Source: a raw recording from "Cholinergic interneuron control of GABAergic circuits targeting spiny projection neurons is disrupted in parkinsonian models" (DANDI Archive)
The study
The authors ask how striatal cholinergic interneurons, which release acetylcholine, act on GABAergic interneurons that regulate spiny projection neurons, and compare healthy mice with Parkinson's disease models.

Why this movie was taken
It is one of many repeated trials measuring electrically evoked acetylcholine release in control and model mice; it was not chosen for what it shows. This is a control male C57BL/6 mouse (mouse 3, slice 2, field 5, trial 2), in a live 280 µm sagittal slice. GRAB-ACh3.0, a membrane sensor, brightens when it binds extracellular acetylcholine. Two-photon imaging, 920 nm. Left: fluorescence, fixed contrast. Right: dF/F against the 3 s before the pulse, -20% (black) to +150% (white). The scanned disc is 50 µm across (about 0.13 µm per displayed pixel); corners and central dot are unscanned. 185 frames, 0 to 9.453 s, about 19.5 per second. A single pulse from a bipolar electrode outside the field is logged at 4.95 s. Three-frame smoothing blurs onset by about a frame; spatial smoothing, stronger on the right, hides fine detail. Flicker is photon noise; motion and bleaching are uncorrected. No drug is named in the caption; the trials table is not given here. No structure is labelled.

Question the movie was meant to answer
Does sensor fluorescence change around a single electrical pulse in control striatum and, if so, when, where and for how long?

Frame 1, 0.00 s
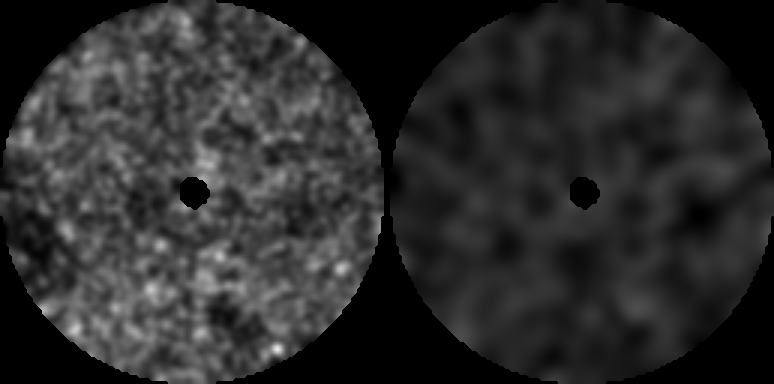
The striatal slice is at rest, about five seconds before the pulse, and GRAB-ACh3.0 reports only its baseline. The field is probably mostly neuropil: spiny projection neuron dendrites, glial processes and axons, including the dense arbors of cholinergic interneurons. Sensor-bearing membranes give the mottled fluorescence, and the dim patches near the edge and below the centre are perhaps cell bodies, myelinated bundles or vessels with little sensor, though nothing here identifies them.

Cholinergic interneurons are a small fraction of striatal neurons, yet from other work they are autonomous pacemakers that fire at 2 to 10 Hz without synaptic input (PMC6587740). Their varicosities release acetylcholine onto nicotinic receptors, including those on some GABAergic interneurons and dopamine axons, and onto muscarinic receptors, including autoreceptors that restrain release. Acetylcholinesterase rapidly hydrolyses the transmitter. The sensor, built on a muscarinic receptor, brightens on binding it, so its signal follows the balance of release and clearance, filtered by its own kinetics.

The pulse should depolarise local axons together and test how much they release and how fast it is cleared. For now dF/F averages about 4 to 5% above the reference, a small excess more like early bleaching than release, with weak patchiness consistent with photon noise. That means no large departure from baseline; it does not exclude steady tonic acetylcholine, which the normalisation removes.

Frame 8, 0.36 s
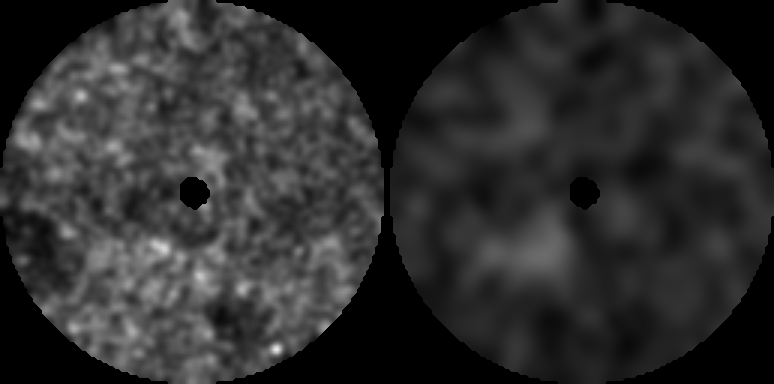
The tissue is probably releasing acetylcholine spontaneously at one spot, more than four seconds before the pulse. GRAB-ACh3.0 brightens in a patch roughly 10 by 13 µm, between the two dim areas in the half of the field below the centre. It is faint at 0.31 s and grows in the same place to about +35% dF/F at 0.36 s, with its brightest part near +50%, while most of the field stays near its starting level. A weaker rise above it is harder to separate from noise.

A cholinergic interneuron firing on its own could do this if a few neighbouring varicosities released together, with diffusion, the sensor's binding time and temporal smoothing spreading the rise over two or three frames. That is a guess, since no axon is labelled and no spike is recorded. The rise is about ten times the usual flicker over an area this large, and the surrounding texture neither shifts nor blurs, so photon noise and tissue movement are poor explanations. If it is release, the slice is not silent before stimulation.

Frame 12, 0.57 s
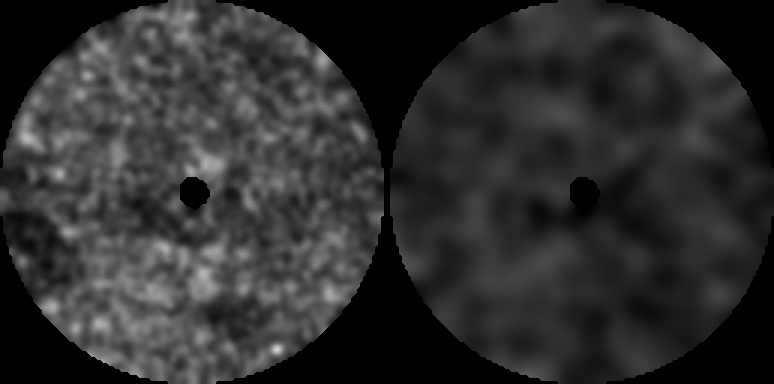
The local acetylcholine signal peaks and then decays. GRAB-ACh3.0 in the patch reaches its maximum at about 0.41 s, averaging +42% dF/F and about +60% at its brightest, stays raised but flatter at 0.46 s, weakens to +27% by 0.51 s and is about 10 points above its surroundings at 0.57 s. The rest of the field brightens only slightly, by about 4 points, and peaks one frame after the patch. That fits a few varicosities releasing together, with a little transmitter or weaker release reaching beyond them, better than strong arbor-wide release.

The fall would require release to stop while acetylcholinesterase hydrolyses the transmitter, diffusion dilutes it and the sensor unbinds. Flattening at 0.46 s could be transmitter spreading, but noise and smoothing could produce the same. The dim areas and the small bright spot near the edge hold position and the tissue texture stays equally sharp, making sideways drift or a focus shift unlikely. Spontaneous release is therefore the better reading, though without a labelled axon or a blocker it is not proven.

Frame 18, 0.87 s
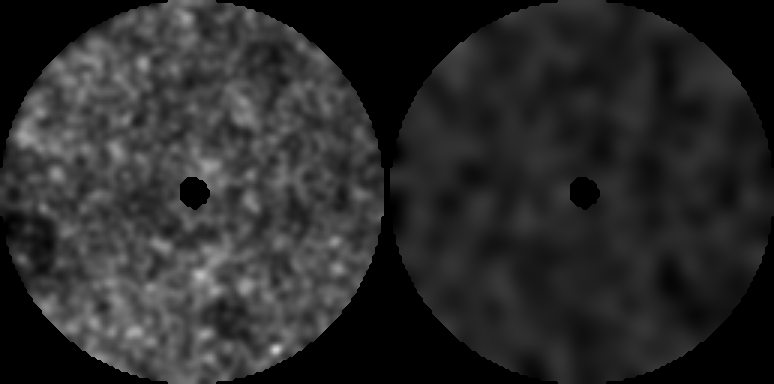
The neuropil is returning to rest, and the earlier local signal does not recur. GRAB-ACh3.0 in that patch loses most of its excess by about 0.62 s, keeps a small remainder near the noise until about 0.77 s, and shows no second rise or clear undershoot by 0.87 s. If the patch was acetylcholine, release there has stopped and the transmitter has been cleared enough for the sensor to return to baseline; a lasting focus change would more likely have left an offset.

The whole disc also settles, from about +7% dF/F at 0.57 s to about +3% now, slightly below where the recording began. This is the tail of the weak, diffuse rise that accompanied the patch. Dilute acetylcholine from the same source, or weaker release elsewhere, could explain it; a small fluctuation in illumination is also possible. The remaining dark and light spots change place between frames, as photon noise would. Ongoing tonic release remains possible, hidden in the baseline.

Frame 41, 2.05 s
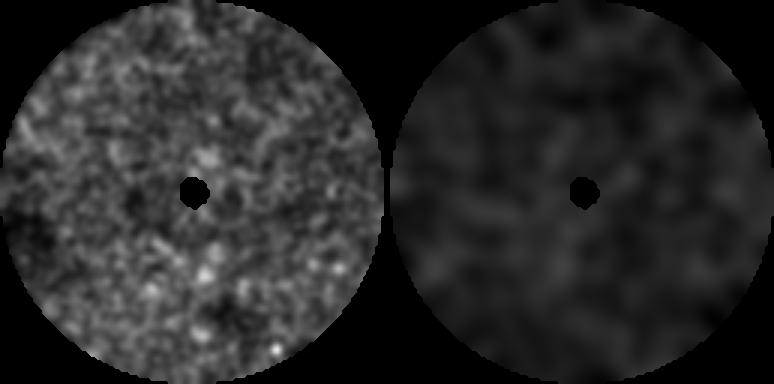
The neuropil stays at rest for this whole second, with no acetylcholine release large enough for GRAB-ACh3.0 to resolve. dF/F stays within a few percent of baseline on average, and the faint light and dark patches, including a brief one beside the centre at about 1.3 s, do not persist or grow in one place as the early patch did. Release too small or too brief to rise above photon noise could still be occurring.

The dim areas and the small bright spot near the edge keep their positions, so the tissue is not drifting sideways appreciably. The field average slips slowly, from about +3% to about +1%. Bleaching could do this without any change in acetylcholine, although a slow fall in tonic transmitter would look the same.

The three seconds that define baseline began at about 1.95 s, so the early patch lies outside that reference and did not inflate it. If cholinergic interneurons are firing tonically here, as they often do in slices, acetylcholinesterase is probably holding the transmitter at a low, roughly steady level that dF/F cannot show.

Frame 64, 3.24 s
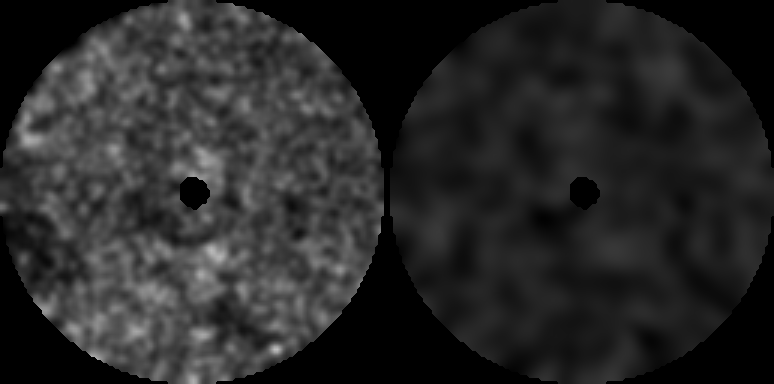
The neuropil stays at rest, and GRAB-ACh3.0 reports no acetylcholine event that grows or persists in one place as the early patch did. Slight brightening beside the centre at 3.03 s has faded by 3.24 s and is no stronger than the flicker elsewhere. Small dF/F dips recur just beside and below the centre from 2.67 s, but they change shape between frames. They lie over weakly fluorescent tissue, where few photons make the ratio noisy, so they are poor evidence for a local fall in acetylcholine.

All of this interval falls inside the baseline window, so a mean near zero is partly built in; the informative point is the lack of any clear transient. The slow slide of about 1% per second continues, as bleaching would produce. Cholinergic interneurons could still be firing, with release and hydrolysis by acetylcholinesterase roughly balanced. If the early patch was spontaneous release, events of that size are infrequent in this small field.

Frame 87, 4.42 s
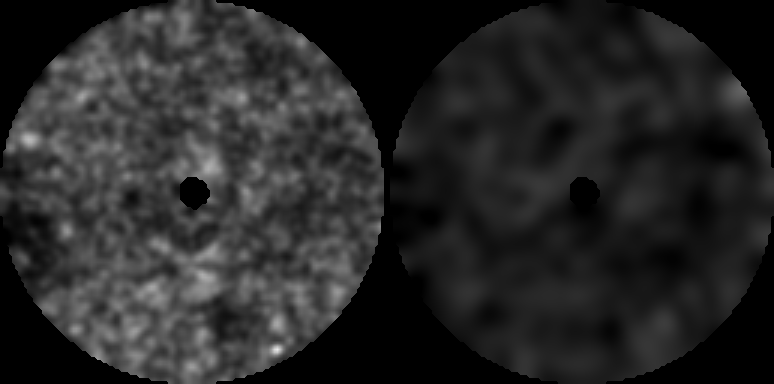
The neuropil remains at rest about half a second before the pulse, with acetylcholine showing no sustained or field-wide departure from its baseline level. GRAB-ACh3.0 stays near zero dF/F over most of the disc. One small spot at the rim, on the side away from the large dim area, reaches perhaps +40% at 4.42 s, but it is absent at 4.21 s. It could be the start of a local release event, but smoothing has fewer pixels to average at the rim, so photon noise is the likelier reading unless it persists. It also shows that amplitude alone is weak evidence for release; the early patch was more convincing because it was larger and rose and fell in one place.

The dim areas and the small bright spot hold position, so the tissue is stable enough for an evoked rise to be compared with this baseline. Any tonic firing by cholinergic interneurons remains hidden in it.

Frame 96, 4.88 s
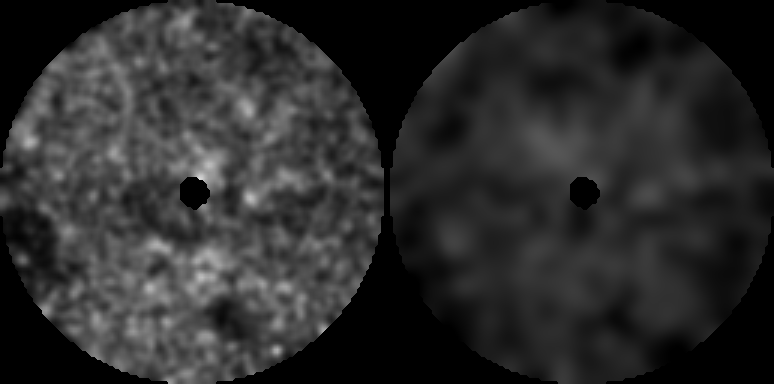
The acetylcholine level probably stays at rest until about 4.83 s, then the neuropil shows what may be the first trace of the evoked response. At 4.88 s GRAB-ACh3.0 brightens by about 14% dF/F in the inner part of the disc and by about 7% farther out, while the outer part stays at baseline; a broad patch beside the centre averages a little over +30%.

This frame precedes the logged pulse at 4.95 s, so the rise should not be read as release before stimulation: three-frame smoothing can carry signal back from the next frame, during which the pulse probably falls. The centre-weighted pattern need not mark where release begins. The disc with its unscanned centre suggests a spiral scan, and if each sweep ends at the centre, only the inner tissue is sampled after the pulse in that frame. Many cholinergic varicosities are probably being recruited together, unlike the confined early patch; noise remains possible until later frames show whether the rise grows.

The rim spot seen at 4.42 s fades without developing, which favours photon noise. The dim areas hold position, arguing against sideways movement.

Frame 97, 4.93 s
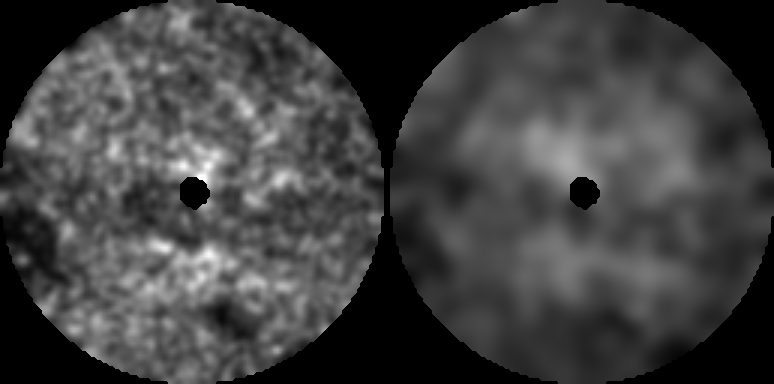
The neuropil now appears to be releasing acetylcholine across most of the field, which supports reading the faint rise at 4.88 s as the first trace of the evoked response. GRAB-ACh3.0 climbs in one frame from about +5% to +28% dF/F on average: near +47% in the inner disc, +31% farther out and +16% in the outer part, with a maximum of about +90% in the patch beside the centre. The logged pulse probably falls within this frame, and smoothing borrows from the next, so onset cannot be timed more finely.

Most likely the pulse fires many cholinergic axons together, and calcium entry at their varicosities triggers release within milliseconds; the sensor's slower binding would stretch the rise. Glutamatergic drive onto cholinergic interneurons could contribute later.

The smooth fall in brightness from centre to edge is probably scan order rather than anatomy: fields from other mice in this study brighten centre-first too, as expected if each sweep reaches the centre last. Smaller contrasts, such as the patch beside the centre and the weak rise at the large dim area, could reflect denser varicosities or more responsive sensor. The dim areas hold position, making movement an unlikely cause.

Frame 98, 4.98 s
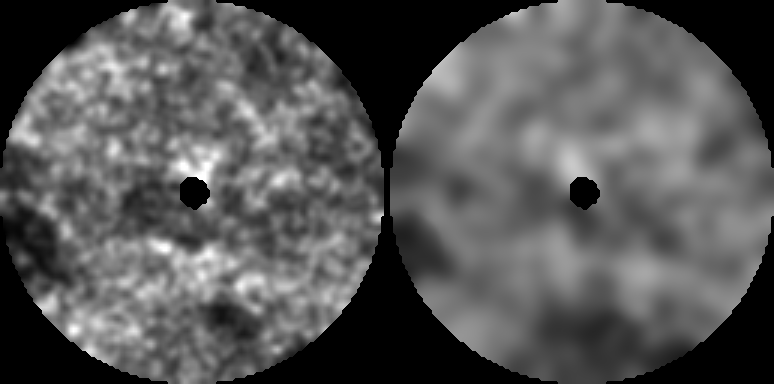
The evoked acetylcholine signal is still climbing and now includes nearly the whole neuropil, confirming that 4.88 s was the smoothed leading edge of this response. GRAB-ACh3.0 rises from about +28% to +54% dF/F on average, and to roughly +110% beside the centre. The outer tissue gains most, from +16% to +51%, and has almost caught up with the inner disc at +60%.

This levelling fits many varicosities across the field releasing together. A wave of acetylcholine spreading outward from the centre is not needed: the inner tissue was probably just scanned later in the frame that contained the pulse, and a full sweep after the pulse removes most of the difference. Diffusion into the gaps between varicosities and further sensor binding may add to the rise. Release itself may already be over, since the sensor responds more slowly than vesicles fuse.

The large dim area at the edge and the one below the centre stay near +10%. Cell bodies, vessels or myelin with little responsive membrane could explain this; low acetylcholine there is not shown.

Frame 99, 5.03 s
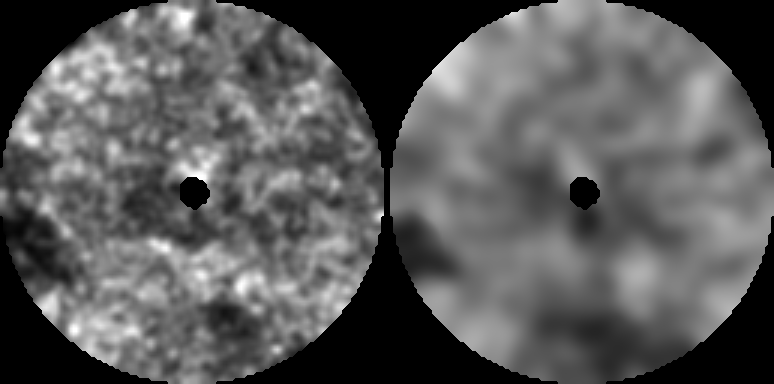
The evoked acetylcholine signal has stopped climbing and is at or near its peak, about 80 ms after the pulse. GRAB-ACh3.0 holds near +57% dF/F on average, after gaining about 26 points in the frame before. Binding and unbinding of the sensor are now probably close to balance: a brief burst of release is likely over, while acetylcholinesterase and diffusion begin to lower the transmitter.

The inner disc falls from about +60% to +50%, and the patch beside the centre with it, while the outer tissue rises to about +62% and one rim zone exceeds +110%. This looks like transmitter leaving the centre for the rim, but scan order explains it better: tissue sampled last in the sweep is caught about a frame later in its decay, just as it was caught earlier in its rise. The whole neuropil could therefore be following the same time course. The rim zone's higher peak is not explained by timing, and may mean denser release sites or more responsive sensor there. The darker spot just below the centre lies where the ratio was already unreliable, so it is weak evidence for faster clearance.

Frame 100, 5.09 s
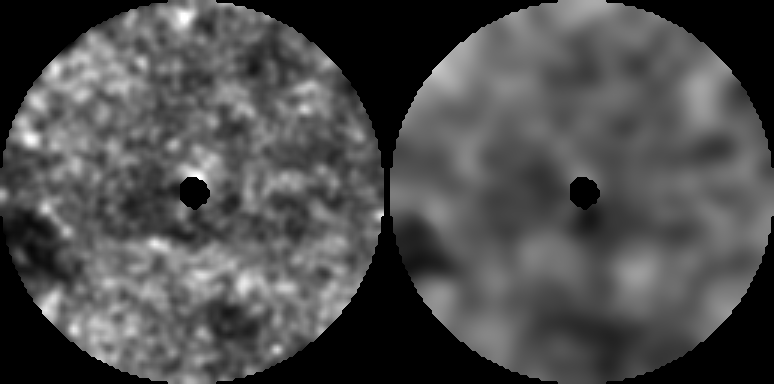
The evoked acetylcholine signal has passed its peak and is falling across the neuropil, about 135 ms after the pulse. GRAB-ACh3.0 drops from about +57% to +43% dF/F on average. The inner disc is lower, near +36%, than the outer tissue, near +48%, which fits the centre being sampled later in each sweep rather than cleared faster.

Release has most likely ended or become too small to offset clearance. Acetylcholinesterase hydrolyses the transmitter, diffusion dilutes it, and sensor unbinding probably sets part of the pace, so free acetylcholine may have fallen sooner and faster than this signal. Autoreceptors could also restrain further release, but the movie cannot show that.

The brighter zones near the rim and below the centre dim too but stay above their surroundings, with no front moving outward. That fits clearance acting throughout the tissue better than transmitter draining from one source. The dim areas hold position, so sideways movement does not explain the fall.

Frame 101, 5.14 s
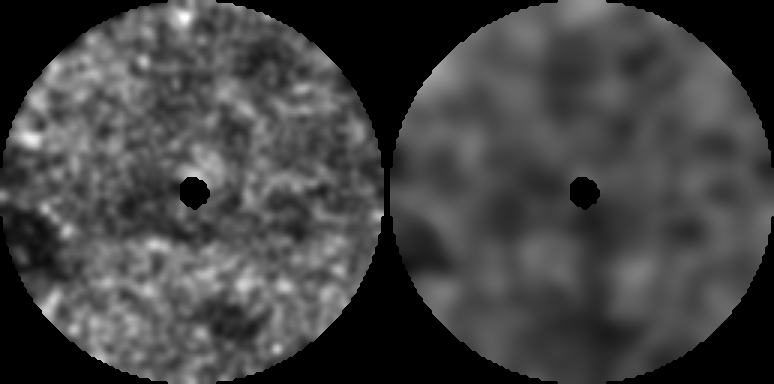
Clearance of the evoked acetylcholine continues across the neuropil about 190 ms after the pulse. GRAB-ACh3.0 falls from roughly +43% to about +31% dF/F on average, leaving a little over half of the peak. The last two steps each removed about a quarter of the signal, which would suit a roughly exponential decay lasting a few hundred milliseconds, though two frames cannot establish its shape.

Such a decline is what a brief burst would leave as acetylcholinesterase removes transmitter and the sensor unbinds; sustained release strong enough to hold the signal up is unlikely. Weak continuing release could still be slowing the fall.

The zones at the rim and below the centre dim as well but remain brighter than their neighbours, while the patch beside the centre no longer stands out much. New small dark spots are no stronger than the flicker, so they do not show local differences in hydrolysis.

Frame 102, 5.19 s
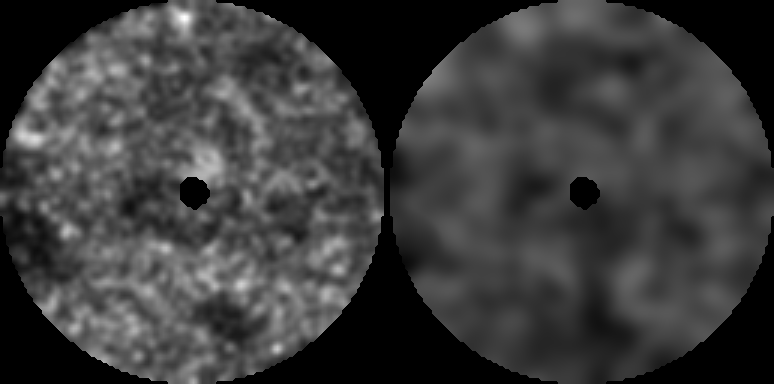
Clearance of acetylcholine continues at about the same fractional pace roughly 240 ms after the pulse. GRAB-ACh3.0 falls from about +31% to +23% dF/F on average, now about 40% of its peak. Three successive losses of about a quarter strengthen the case for a roughly exponential decay, with a time constant near 200 ms, and give no sign of a second wave of release.

That rate combines hydrolysis by acetylcholinesterase, diffusion and sensor unbinding. Hydrolysis probably matters: in other striatal slices, an inhibitor of the enzyme prolonged evoked GRAB-ACh3.0 signals (PMC13449880). The early spontaneous patch faded at a similar pace, with a time constant near 170 ms. That supports reading it as acetylcholine, and suggests that escape into quiet surroundings, available to a small source but not to field-wide release, did little to hasten its fall.

The zones at the rim dim but stay highest, as expected if regions share a similar decay from different peaks. The dim areas are near baseline, and smaller contrasts shift between frames as noise does.

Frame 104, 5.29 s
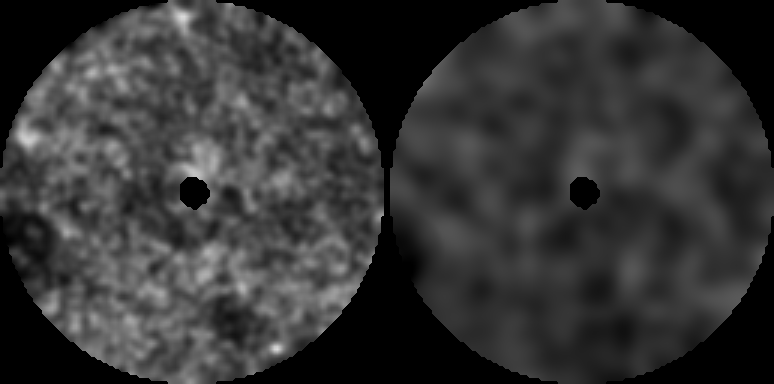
The neuropil goes on clearing the evoked acetylcholine, and about 340 ms after the pulse a small residue remains. GRAB-ACh3.0 falls from roughly +23% to +18% and then to about +15% dF/F on average, about a quarter of its peak. Each frame still removes about a fifth of what is left, so the roughly 200 ms time constant holds. Nothing suggests renewed release strong enough to interrupt the decay, although cholinergic interneurons could be firing weakly beneath it.

The brighter zones at the rim and below the centre are merging into their surroundings, as expected if acetylcholinesterase, diffusion and sensor unbinding act at similar rates everywhere. Remaining streaks beside and below the centre are too close to noise to identify lingering transmitter. The large dim area dips below baseline at its edge, but few photons there make the ratio unreliable, so this does not show acetylcholine falling below its resting level.

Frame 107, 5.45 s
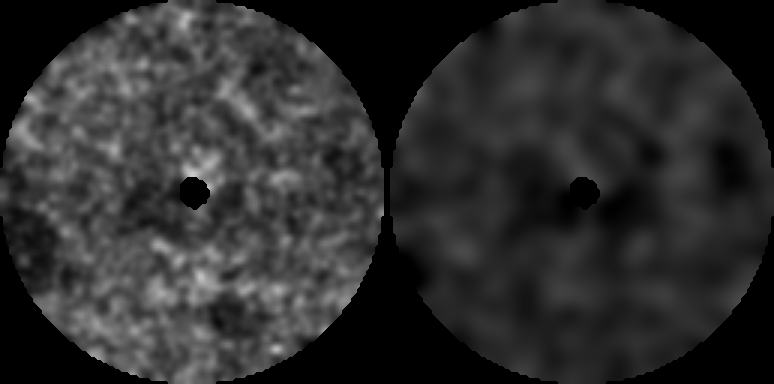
The neuropil has cleared most of the evoked acetylcholine by about 500 ms after the pulse. GRAB-ACh3.0 falls from roughly +15% to about +6% dF/F on average, close to what the earlier 200 ms decay predicts, with no slow tail or second rise. A brief release followed by hydrolysis, diffusion and sensor unbinding still accounts for the response.

Beside and below the centre, the signal dips to perhaps -10 to -15% from 5.34 s and the dips broaden by 5.45 s; another persists near the rim. Cholinergic interneurons can pause after excitation, and autoreceptors can restrain release, so tonic acetylcholine could be falling below its resting level there. However, the central dips recur where similar ones appeared before the pulse, in weakly fluorescent tissue, and smoothing prolongs noise. A slight focus change is also possible. Only a sustained, field-wide undershoot would make a pause more convincing.

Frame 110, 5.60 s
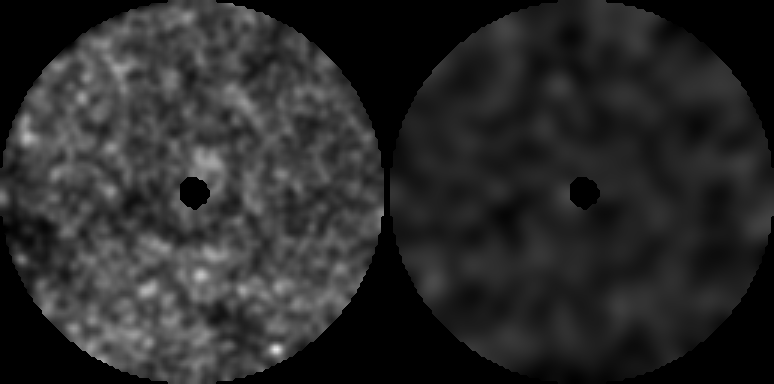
The neuropil has returned close to its resting acetylcholine level about 650 ms after the pulse. GRAB-ACh3.0 slips from roughly +6% dF/F to about +2% on average, about what a 200 ms decay from a peak just under +60% would leave. Release, hydrolysis, diffusion and sensor unbinding together therefore account for a response lasting around half a second, with no obvious slow tail.

The dips beside and below the centre shrink at 5.50 s and are largely filled by 5.60 s, as is the one near the rim, while weaker ones appear elsewhere. That weakens the case for a local fall below resting acetylcholine and favours noise in weakly fluorescent tissue. A pause in cholinergic interneuron firing is not excluded: it could be small, or hidden while residual transmitter clears, and would now have to appear as a field-wide undershoot.

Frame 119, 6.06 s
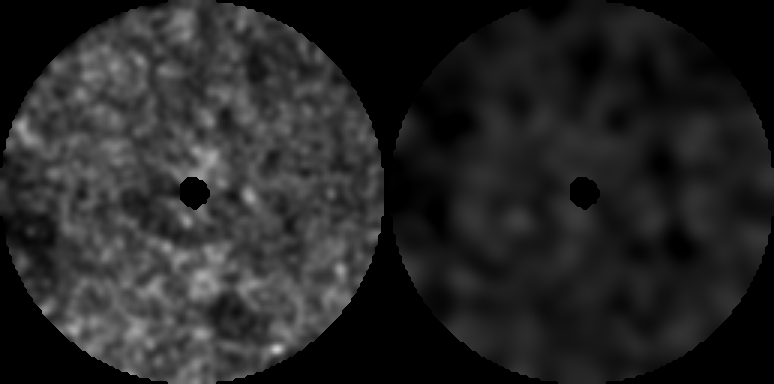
The neuropil stays close to its resting acetylcholine level until about 1.1 s after the pulse, with neither a slow tail nor a second wave of release. GRAB-ACh3.0 slides on average from about +2% to -2.5% dF/F, so the evoked transmitter has been cleared as far as this sensor can resolve.

That slight negative value is not good evidence for a pause in cholinergic interneuron firing. The field was already losing about 1% per second before the pulse, probably through bleaching, and that trend alone would bring it to about -3% by now. Local dips come and go: one beside the centre at 5.75 s is gone by 5.86 s, while others recur at the rim next to the large dim area and widen there at 6.06 s. Few photons make the ratio unreliable in that area, and a slight focus change could add to it, so a local fall in acetylcholine is not shown. A pause could still be hidden if tonic acetylcholine was already too low for its loss to dim the sensor measurably.

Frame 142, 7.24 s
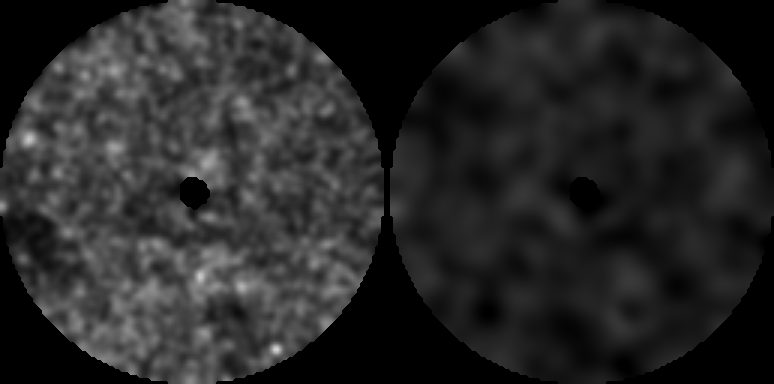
The neuropil stays near its resting acetylcholine level until about 2.3 s after the pulse, so the evoked release leaves no lasting change that GRAB-ACh3.0 can resolve. dF/F averages about -1 to -3%, with no slow tail, rebound or second local event like the early patch.

The dip at the rim beside the large dim area, widest at 6.06 s, has largely filled by 6.27 s, which favours noise over a local fall in acetylcholine. Later dips, including one against the centre at 7.24 s, appear in different places and do not build into a distinct field-wide undershoot. A pause in cholinergic interneuron firing could still have gone unseen, but nothing here supports one.

The small deficit is no larger than the slow decline already under way before the pulse, so bleaching can account for it. Tissue structure stays equally sharp and in place, making focus drift unlikely. Any resumed tonic firing would again be balanced by acetylcholinesterase and hidden in that baseline.

